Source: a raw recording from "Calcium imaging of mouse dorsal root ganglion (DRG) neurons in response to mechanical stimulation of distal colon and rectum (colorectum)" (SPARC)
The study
The authors image dorsal root ganglia (DRG), still connected to the colorectum ex vivo in warm Krebs solution, to characterise how colorectal afferents respond to chemical stimuli (acidic hypertonic solution, inflammatory soup) and where they lie across thoracolumbar and lumbosacral ganglia. Mechanical stimuli (distension, mucosal shear) came first.

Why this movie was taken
It is one of many recordings collected to find responsive neurons ganglion by ganglion. It shows the L6 DRG of mouse 20201006 (saline group) during graded colorectal distension (steps from 15 to 60 mmHg, read from the file name); "Lyr2" is probably a second focal layer. VGLUT2 sensory neurons express GCaMP6f (brighter when calcium rises); widefield. Only a small share of a ganglion's neurons serve the colon. Left: fluorescence as deposited, reduced in size. Right: the same field, aligned, showing each spot's rise over baseline relative to its surroundings (black none, white 8%), lightly smoothed; it hides field-wide changes, and focus shifts, movement, debris or dust can light it up. 175 frames, one kept in 7, so brief events can be missed. Stimulus onsets, frame times and scale are not recorded; complete recordings of this series last about 30 to 35 s.

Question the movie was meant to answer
Do any neurons in this ganglion change their calcium signal during colorectal distension, and if so which, when and for how long?

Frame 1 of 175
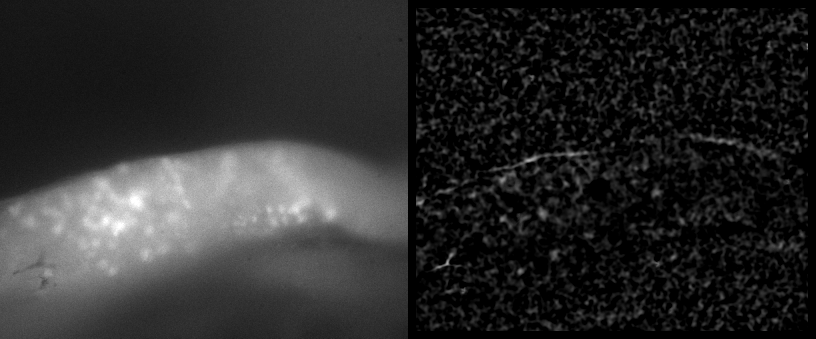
The L6 dorsal root ganglion holds the cell bodies of sensory neurons, each sending one axon branch to the periphery and another to the spinal cord. Here VGLUT2 neurons carrying GCaMP6f appear as rounded somata, densest in one large cluster, with a smaller row along the opposite margin; the smoother tissue around them is probably mostly axon bundles and out-of-focus cells. From other work, a few L6 neurons reach the colorectum, largely through the pelvic nerve. Distension stretches their endings, opens mechanically gated channels and triggers spikes; those that invade the soma open voltage-gated calcium channels, so GCaMP brightens and then fades over seconds as calcium is cleared. The graded pressure steps ask which neurons are stretch-sensitive and at what threshold.

At this moment the ganglion shows no convincing response. Many somata are already bright, but resting brightness mixes indicator expression, basal calcium and depth, so it does not identify active cells. The rise map has only a few faint, soma-sized spots within the main cluster, barely above the noise, which could be slight calcium differences or focus. The stronger lines follow the ganglion's border and surface debris, indicating small tissue displacement rather than firing. Whether pressure has been applied yet is unknown.

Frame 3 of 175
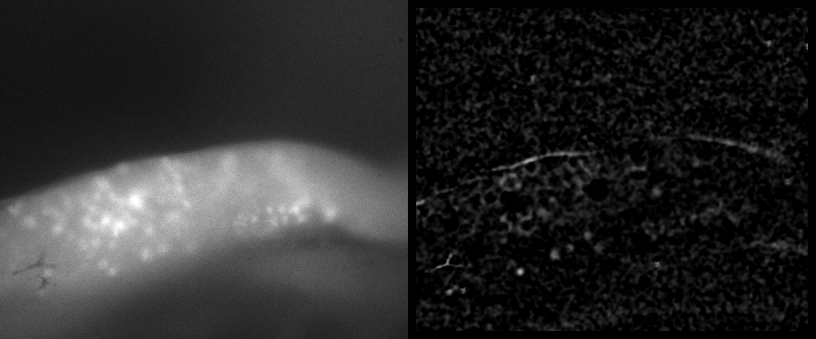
One neuron is the first candidate for a calcium rise: an isolated soma at the cluster's margin opposite the ganglion's long outer border. It was barely detectable at the start, then brightened into a compact spot and held there over the next two frames. Filling the soma fits spike-driven calcium entry, but the rise is only a few percent, so a distension response cannot yet be claimed; spontaneous firing or a focus change could do the same.

Focus is a real concern because many somata in the main cluster now appear as dark centres with brighter rims. Calcium is unlikely to fall together in so many neurons within probably under half a second. More likely the ganglion shifted slightly in depth, spreading light from each soma into its surroundings. Debris beside the candidate brightened too, which supports movement. A few fainter soma-sized spots nearby remain ambiguous, and the row of neurons along the opposite end shows no distinct rise.

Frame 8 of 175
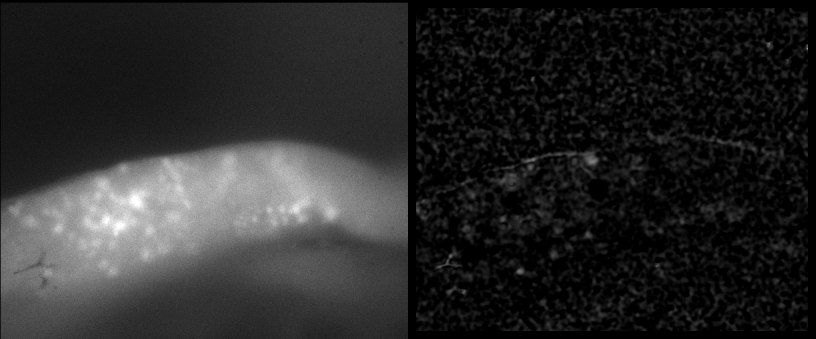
A neuron just under the ganglion's long outer border, at the edge of the main cluster, now gives the best evidence so far of a calcium rise. It was absent at frame 3, emerged over the next two frames, strengthened and was still raised at frame 8. If the movie spans the usual 30 to 35 s, that is a rise within about half a second, fast enough for a spike burst opening somatic calcium channels, with GCaMP6f following.

What favours calcium over movement is the timing: this soma held its signal while the bright rims around other somata, the border line and the debris all faded, as if the tissue were returning to its baseline focus. The first candidate faded along with them, so its rise now looks more like a focus effect. The new signal is only a few percent and touches the moving border, so some displacement may contribute. Without a pressure trace, distension and spontaneous firing cannot be separated.

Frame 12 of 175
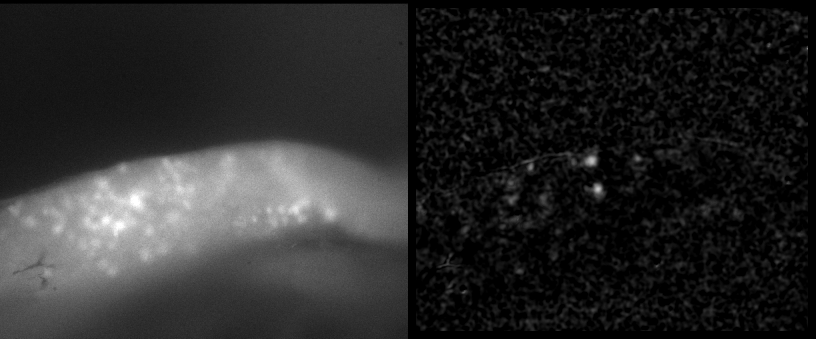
A second neuron has now joined the first, and together they are the strongest evidence yet that individual cells are raising their calcium. The soma under the long outer border dimmed slightly and then jumped again at frame 11, as a fresh spike or short burst would make it do. The new one, slightly deeper in the ganglion, gained about 12% in fluorescence between frames 8 and 12, under a second if the recording has its usual length, so spikes are adding calcium faster than it is cleared. Its earlier dark patch only means that the map's baseline lies above this cell's resting level.

The deeper cell began to rise within about a frame of a small tissue shift at frame 8, but it kept climbing after the tissue had settled and while most somata stayed quiet, so movement alone is a poor explanation. A first pressure step that tugs the ganglion and excites this afferent would fit, though that is a guess. A third, fainter spot farther along the border appeared in one step with the shift, so displacement explains it better.

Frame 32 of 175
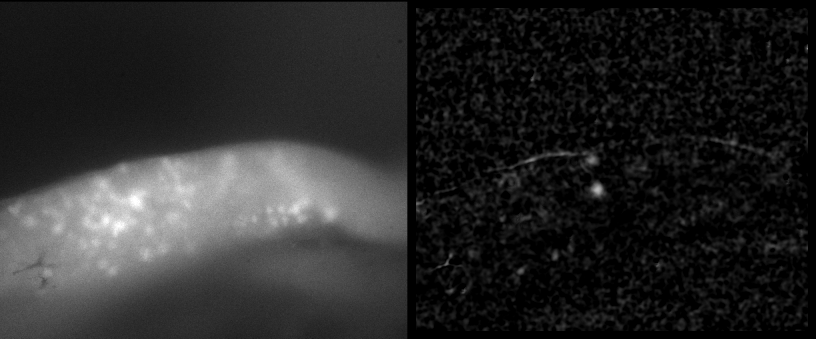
The two responding neurons now separate: the deeper one keeps its calcium high, while the one under the outer border fires brief, separate transients. The deeper soma reached about 16% above rest by frame 14, held near that level to frame 31 and was only slightly lower at 32, roughly four seconds if the recording has the usual length. In mouse ganglia imaged this way, fluorescence usually returns to baseline within one to two seconds and summates above about 0.5 Hz (PMC6513768), so continued firing is likely. Sustained firing would suit a slowly adapting stretch afferent, but without pressure timing this remains a guess.

The border neuron peaked near frame 16, faded almost to background by 30, then jumped by about 5% at frame 31. The jump came a frame before the border and debris sharpened at 32, so calcium entry explains it better than movement, and its size would suit one or a few spikes. A soma toward the ganglion's far end also flashed clearly near frame 18; another near the debris around frame 22 is a weaker candidate.

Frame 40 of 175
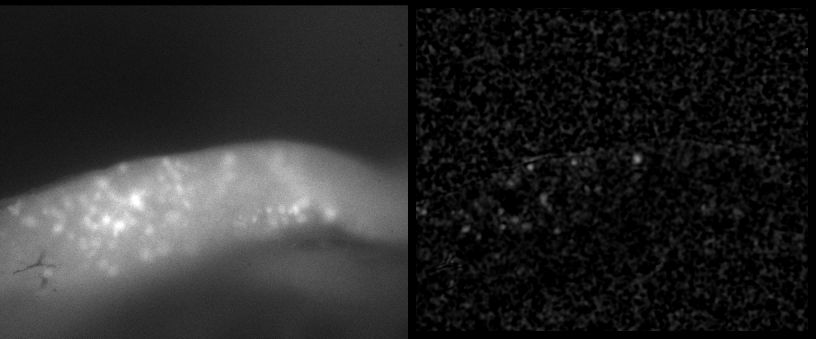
The deeper neuron has now largely stopped firing, although its calcium is not yet back to rest. Its fluorescence began to fall as the tissue shifted at frame 32, then slid smoothly from about 14% to 8% above rest by frame 39 while the border and debris lines changed little, so movement alone explains the slide poorly. Pumps and buffers are probably removing calcium, about half of it in one and a half seconds; the map loses the cell near frame 39 only because its baseline is set above rest. From the shift at frame 8 to the one at 32, the bout lasted about 24 frames, close to the 5 s pressure steps published for this preparation (PMC6513768) if a frame lasts about 0.2 s. The border neuron's transient faded over the same frames.

At frame 40 a soma farther along the outer border brightens abruptly, near the faint candidate noted at frame 12. Smaller spots light up across the main cluster in the same frame as the border lines weaken, so a tissue or focus shift probably explains most of these, including this soma.

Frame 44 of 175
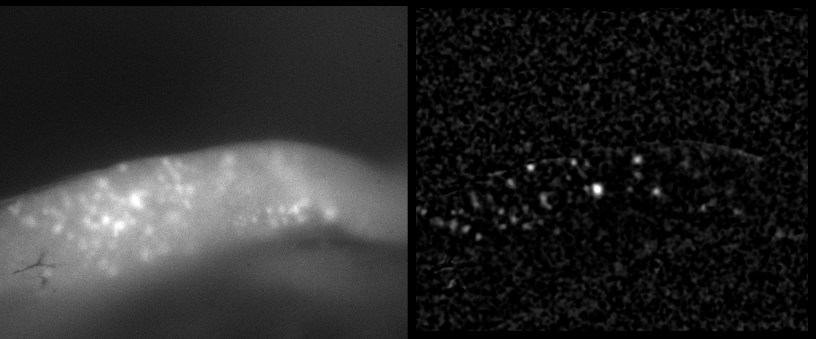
The earlier deeper neuron, on the side of the main cluster facing the ganglion's middle, is firing again, the clearest event in this interval. Its soma lies exactly where the first bout did. From a residue of about 9% above rest at frame 40 it climbed to about 19% at 44, near or beyond the map's 8% ceiling, in probably under a second. That steady climb suggests repeated spikes adding calcium faster than it is cleared. Its neighbours had already jumped at frame 40 and barely changed afterwards, so focus alone cannot explain it. The new bout starts about 32 frames, probably six seconds, after the first, and both follow the same tissue shift, as successive pressure steps might produce.

Farther toward the middle, a fainter soma rises steadily from about frame 41 and may be a second, weaker responder. The outer-border soma stays raised, but so do many cluster spots, some crescent-shaped like displaced cell edges, so its persistence does not rule out a lasting focus shift.

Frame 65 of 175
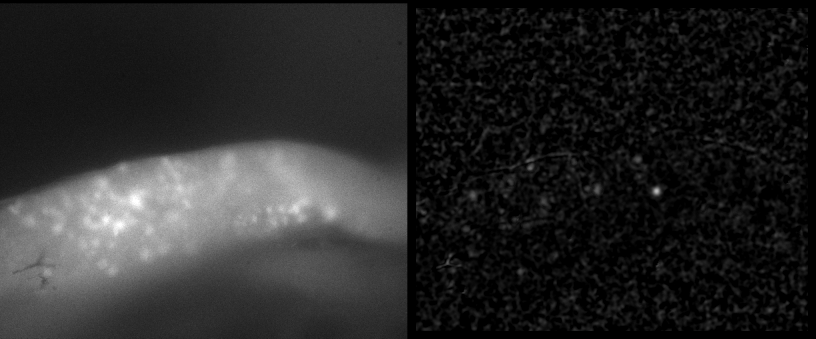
The strong neuron fired through a second long bout and is now losing its signal as the tissue shifts back. It stayed close to its peak from frame 44 to 63, probably about four seconds, then fell from about 16% to 10% above rest by frame 65, together with the crescents and border spots. The shift may sharpen this fall, but the hold followed a climb that continued after the tissue had settled, so most of it was probably calcium. The bout lasted about as long as the first, as repeated pressure steps would make it do.

Two other neurons fire on their own schedules. The soma toward the ganglion's middle faded by frame 55, rose abruptly at 60 to 62 and is still bright at 65, just as nearly every other spot is lost. The border neuron seen at the start jumped near frames 48 and 54 and faded over about a second each time while its neighbours held steady, again like single spikes or short bursts. Neither pattern follows the tissue.

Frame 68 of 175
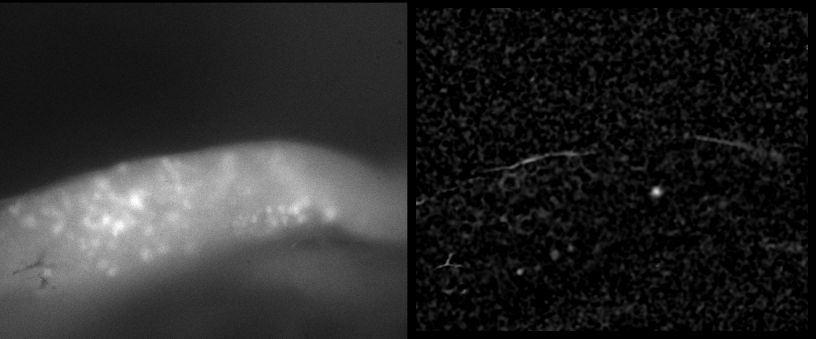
The neuron toward the ganglion's middle is still holding its calcium high, while the strong neuron's second bout ends. The tissue finished shifting between frames 64 and 66: the outer border and debris sharpened, and the remaining faint spots under the border and in the main cluster were mostly lost. The middle soma stayed compact and about as bright through frame 68, so displacement cannot easily explain it. Spiking has probably continued, with calcium entry roughly matching clearance, but the interval is probably only about half a second, short enough for GCaMP6f's slow decay to contribute. The strong soma drops below the map's threshold, although it remains well above its resting level, so calcium is still being cleared.

Two or three small somata at the cluster's margin opposite the outer border brightened as the tissue shifted. One is the first candidate itself, and dark-centred, bright-rimmed cells are back as at frame 3, so focus is the likelier cause. Whether distension drives the middle neuron remains undecided.

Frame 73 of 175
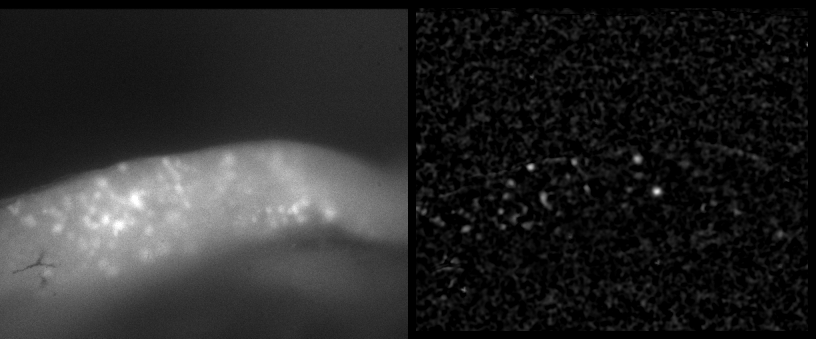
The neuron toward the ganglion's middle keeps its calcium raised through a second tissue shift, which makes real activity in this cell more convincing. Its soma dipped only slightly around frames 70 to 71 and was compact and bright again at 73. Counting from frame 65, that is probably about one and a half seconds, so continued spiking is likely, with calcium entry roughly balancing clearance.

Most other changes follow the ganglion's movement. The small somata at the opposite margin faded along with the border and debris lines, supporting focus as their cause. Then, within one frame, somata along the outer border and crescents across the main cluster lit up together, much as around frame 44. A recurring tissue position explains this better than simultaneous firing, and further weakens the border soma of frame 40 as a responder.

A compact soma between the persistent neuron and the outer border also appeared at 73. It could be newly firing, but it sharpened in the same frame, so its persistence needs testing.

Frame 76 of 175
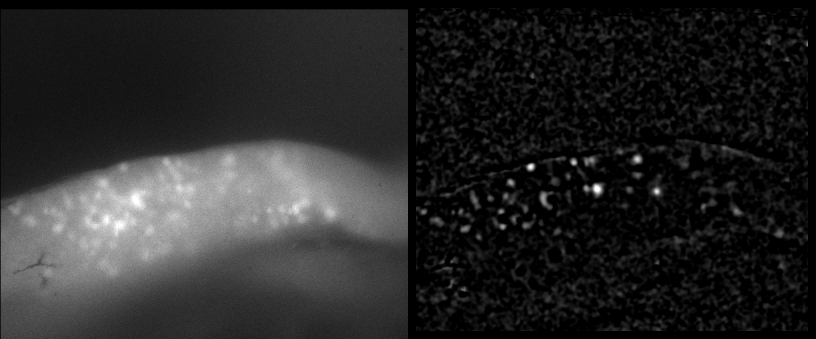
The strong neuron on the side of the main cluster facing the ganglion's middle is firing again, its third bout. Its soma could not be picked out at frame 73, was faint at 74, clear at 75 and near or beyond the map's ceiling at 76, a climb from about 7% to 18% above rest in probably 0.6 seconds. The border spots and crescents had jumped at frame 73 and levelled off, so this continued rise suggests calcium accumulating over repeated spikes.

Its climbs at frames 9, 41 and 74 all followed the tissue's move into the same position, about six seconds apart. A repeated pressure step that tugs the ganglion and excites this afferent would explain all three, but that is a guess.

The neuron toward the middle is dimming by frame 76, perhaps as its firing slows. The soma between it and the border stays raised without climbing, so displacement remains possible. The border neuron seen since the start jumped again at 75, by about 4%; shift-locked spots had already settled, so a brief spike burst is likely.

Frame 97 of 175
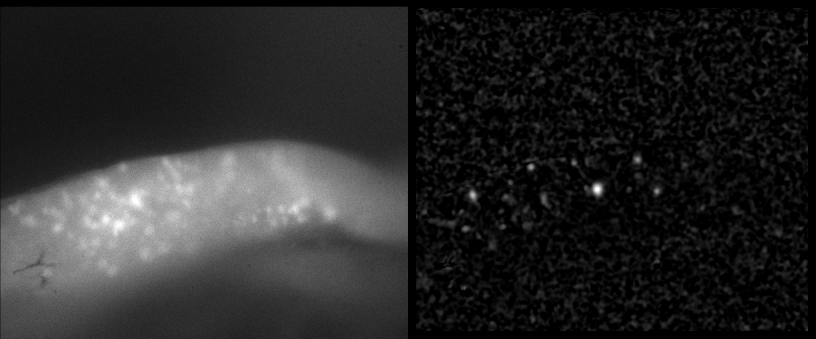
The strong neuron facing the ganglion's middle sustains a large calcium rise, now the most convincing activity in the movie. Its soma stays near or beyond the map's ceiling from frame 76 to 97, probably about four seconds, so repeated spiking most likely keeps calcium entry matched to clearance. Between frames 96 and 97 the border spots and crescents drop together, yet this soma barely changes, so displacement cannot account for its signal. Sustained firing would suit a slowly adapting stretch afferent, but no pressure trace confirms it.

The neuron farther toward the middle brightens again by frame 79, holds to 87, then dims by 90 and partly recovers near 95 while its neighbours stay steady, so its firing probably fluctuates independently. The border neuron gives another brief jump at 93. The soma between the middle neuron and the border falls with the others at 97, favouring displacement.

The soma toward the ganglion's far end that flashed near frame 18 rises again from about frame 90 and is compact and bright at 97 as others fade, so it is probably firing too.

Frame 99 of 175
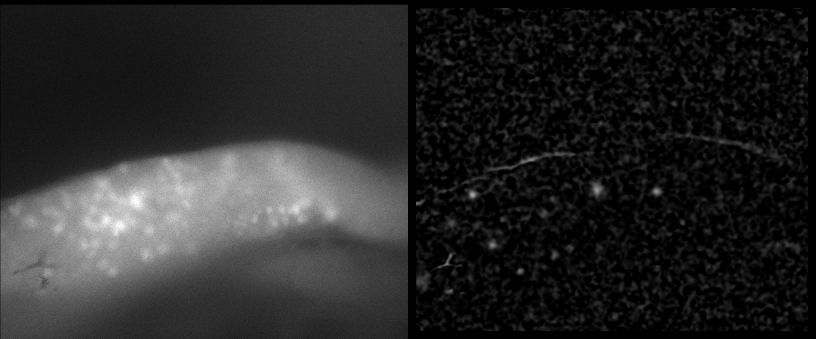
The strong neuron facing the ganglion's middle begins to lose its signal but has not gone silent. Its soma drops from about 17% above rest at frame 97 to about 12% at 99, in probably about 0.4 seconds. Slower spiking, with calcium clearance overtaking entry, would explain this, but the tissue is moving: the outer border and debris sharpen while the border spots, crescents and the soma between the middle neuron and the border disappear. Focus may therefore account for part of the fall, though the spot that remains after its neighbours vanish supports real calcium. This cell also faded as the tissue moved this way at frames 32 and 65, so a pressure step ending could link all three, though that is a guess.

The neuron farther toward the middle stays raised, supporting independent firing, and the far-end neuron survives the shift. Small somata at the opposite margin reappear, as at frame 68, so focus probably explains them. One larger soma at that margin is different: it was not visible at 68 and is now up by about 3%, possibly another neuron starting to fire.

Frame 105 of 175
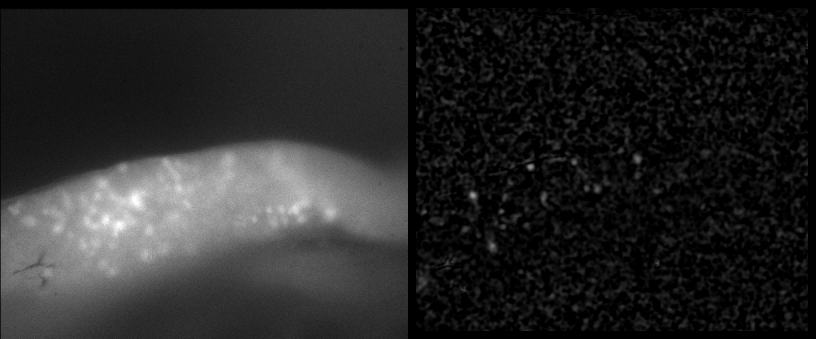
The two most active neurons lose most of their calcium signal. The strong soma facing the ganglion's middle dims steadily from about 12% above rest at frame 99 to about 8% at 104, where the map no longer shows it; the one farther toward the middle holds to 100, then fades to a trace by 103 to 104. The border and debris lines barely change meanwhile, so this is most likely calcium clearance after spiking stops, still incomplete after more than a second. The far-end neuron and the soma at the opposite margin both stay raised, each on its own course.

At 105 the tissue jumps back to its position of frames 40 and 73: border spots and crescents return, and the strong neuron just begins to brighten again. These shifts recur about every 32 frames, probably six seconds. Other recordings, one at a different focus in this ganglion and one from another mouse's L1 ganglion, shift at the same frames. A timed stimulus explains that better than the colon's own contractions, so the shifts most likely mark successive pressure steps.

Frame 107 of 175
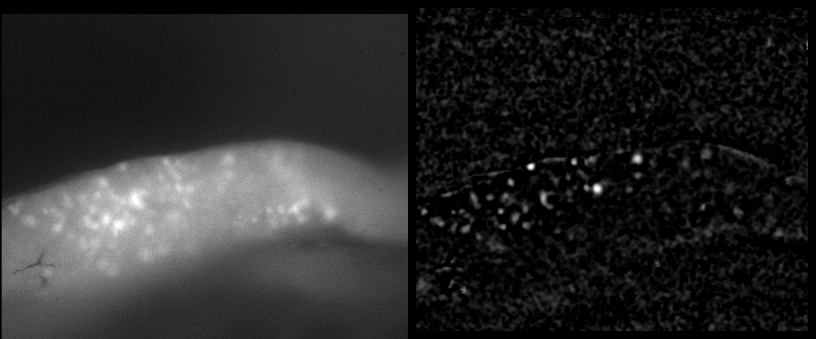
The strong neuron facing the ganglion's middle starts a fourth calcium rise. Its soma is faint at frame 105, clear at 106, and near the map's ceiling at 107, a climb from about 11% to 17% above rest in probably 0.4 seconds. The border somata and crescents jump by 106 and then level off while this cell keeps brightening, which fits calcium accumulating over a spike burst on top of some displacement.

Its climbs begin near frames 9, 41, 74 and 105, each within about a frame of the same tissue shift. That repetition argues against random firing, and four evenly spaced onsets are what the four published pressure steps of 15, 30, 45 and 60 mmHg would produce (PMC6513768). The neuron would then respond from the lowest pressure, although traction on the ganglion could also contribute.

The border neuron jumps again at 107, briefly. The far-end neuron loses its compact spot as the tissue settles, so its calcium has probably begun to fall, with displacement possibly adding to it.

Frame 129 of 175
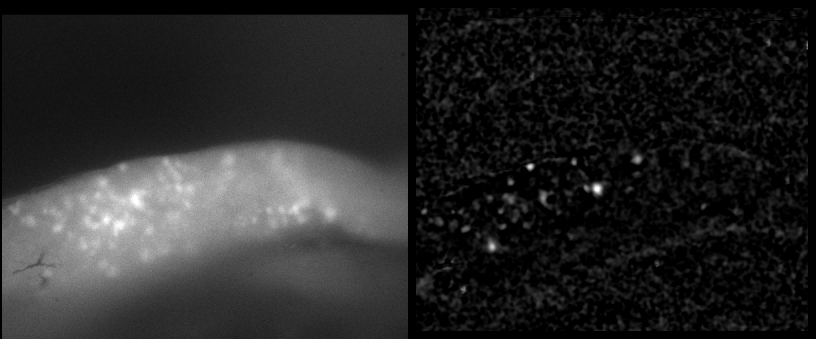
The strong neuron facing the ganglion's middle sustains its fourth calcium rise, and a second cell strengthens beside it on a different schedule. The strong soma stays near the map's ceiling throughout, probably about four seconds, so repeated spiking most likely keeps calcium entry matched to clearance, as in the previous rises. Its plateau, close to 19% above rest, is little higher than in the first bout, about 16%, so the signal shows at most weak grading.

The other responder sits at the main cluster's margin opposite the outer border, the soma already raised at frames 99 to 105. It dipped to haze by about 110, was visible again by 114, then compact and bright to 129, about 6% up. It rose after the tissue had settled and held while border spots and crescents dimmed, so displacement explains it poorly. Since it first appeared around the end of the previous bout and rose again late in this one, it does not follow the steps.

A broader soma within the cluster peaked around frames 111 to 114 and faded by 122, probably a short transient. The neuron farther toward the middle shows no clear rise. The shared dimming at 129 resembles frame 97.

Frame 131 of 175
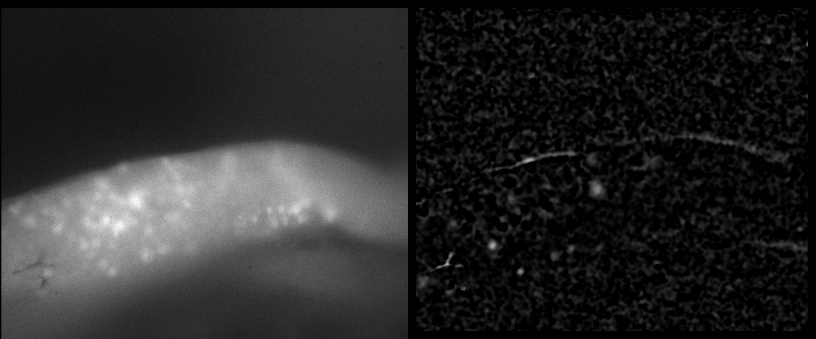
The strong neuron facing the ganglion's middle begins to lose its calcium signal again. Its soma drops from near the map's ceiling at frame 129 to a dim, diffuse spot at 131, from about 19% to 12% above rest in probably 0.4 seconds, as the outer border and debris sharpen and the border spots and crescents disappear. Spiking has probably slowed, letting clearance overtake entry, although blur from the tissue shift may add to the fall.

This decline comes about 32 frames after the one near 98, which followed those near 65 and 32. All four bouts therefore end, as they began, with a tissue shift, and each lasts about 24 frames, close to a published 5 s pressure step (PMC6513768) if a frame lasts about 0.2 s. That makes distension the likeliest driver.

The responder at the opposite margin stays compact through the shift, only somewhat dimmer, supporting real calcium that outlasts the tissue change. The border neuron shows one more brief jump at 130. A smaller soma farther along the margin brightens as before, so focus probably explains it.

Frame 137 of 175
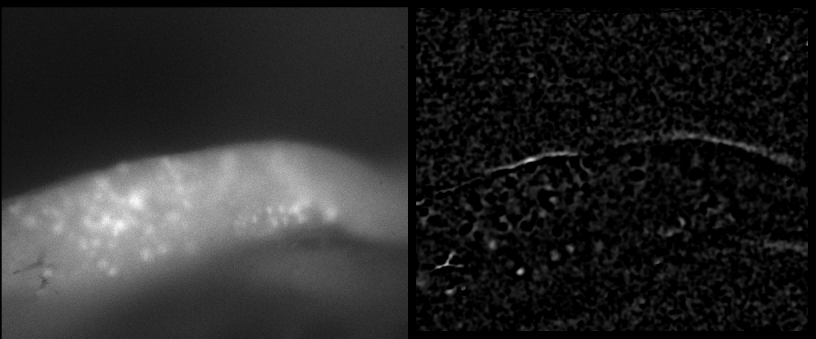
The strong neuron facing the ganglion's middle keeps clearing its calcium, ending its fourth bout. Its soma fades steadily from frame 131, is a trace at 133 and is lost from the map by about 134 to 135, but it is not yet at rest: its fluorescence falls from about 12% to 8% above the resting level by 137. The border and debris lines change only slightly while most of this fall occurs, so ended spiking with pumps and buffers removing calcium explains it better than focus. The same slow decay followed the shifts near frames 32 and 97, so successive bouts start on calcium left over from the one before.

The responder at the opposite margin stays raised through frame 134, then fades to a faint patch by 137. Its separate, later decline supports its own firing and clearance, but dark-centred, bright-rimmed somata appear across the cluster meanwhile, so focus may add to it. That shift also probably explains the smaller neighbour at that margin, which stays bright. By 137 neither responder shows a new rise.

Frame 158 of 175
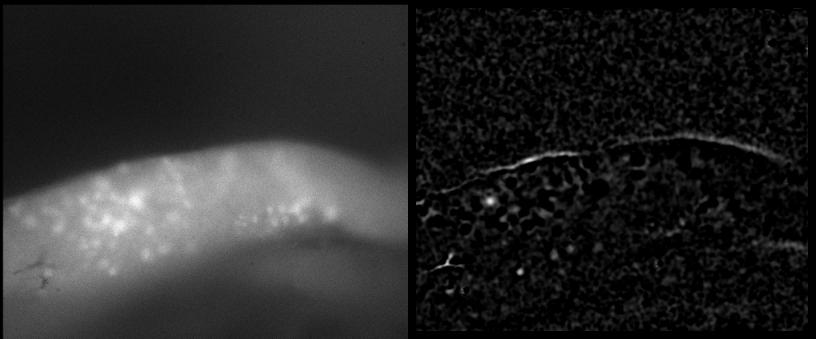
A different neuron, in the main cluster beneath the outer border, now fires while the strong neuron stays silent. Its soma is indistinct through frame 147, shows at most faint haze at 151, is bright but diffuse at 155, and is compact and brighter at 158, about 9% up. Border, debris and neighbouring rims barely change meanwhile, so spike-driven calcium entry explains this better than movement. It is not the far-end neuron of frame 97: that soma lies beside it, on the border side, and gave only a small transient near 151.

The strong neuron's next bout was due around frame 137, yet neither it nor the tissue shift has returned by 158; its leftover calcium simply drains, to about 4% above rest. Four evenly spaced bouts followed by quiet fit a four-step distension series that has ended, the number of steps published for this preparation (PMC6513768). The new cell, starting some four seconds after the last step, would then be firing spontaneously or after pressure release.

The responder at the opposite margin has lost its remaining patch, consistent with completed clearance; its small neighbour stays steady, as a lasting focus offset would produce.

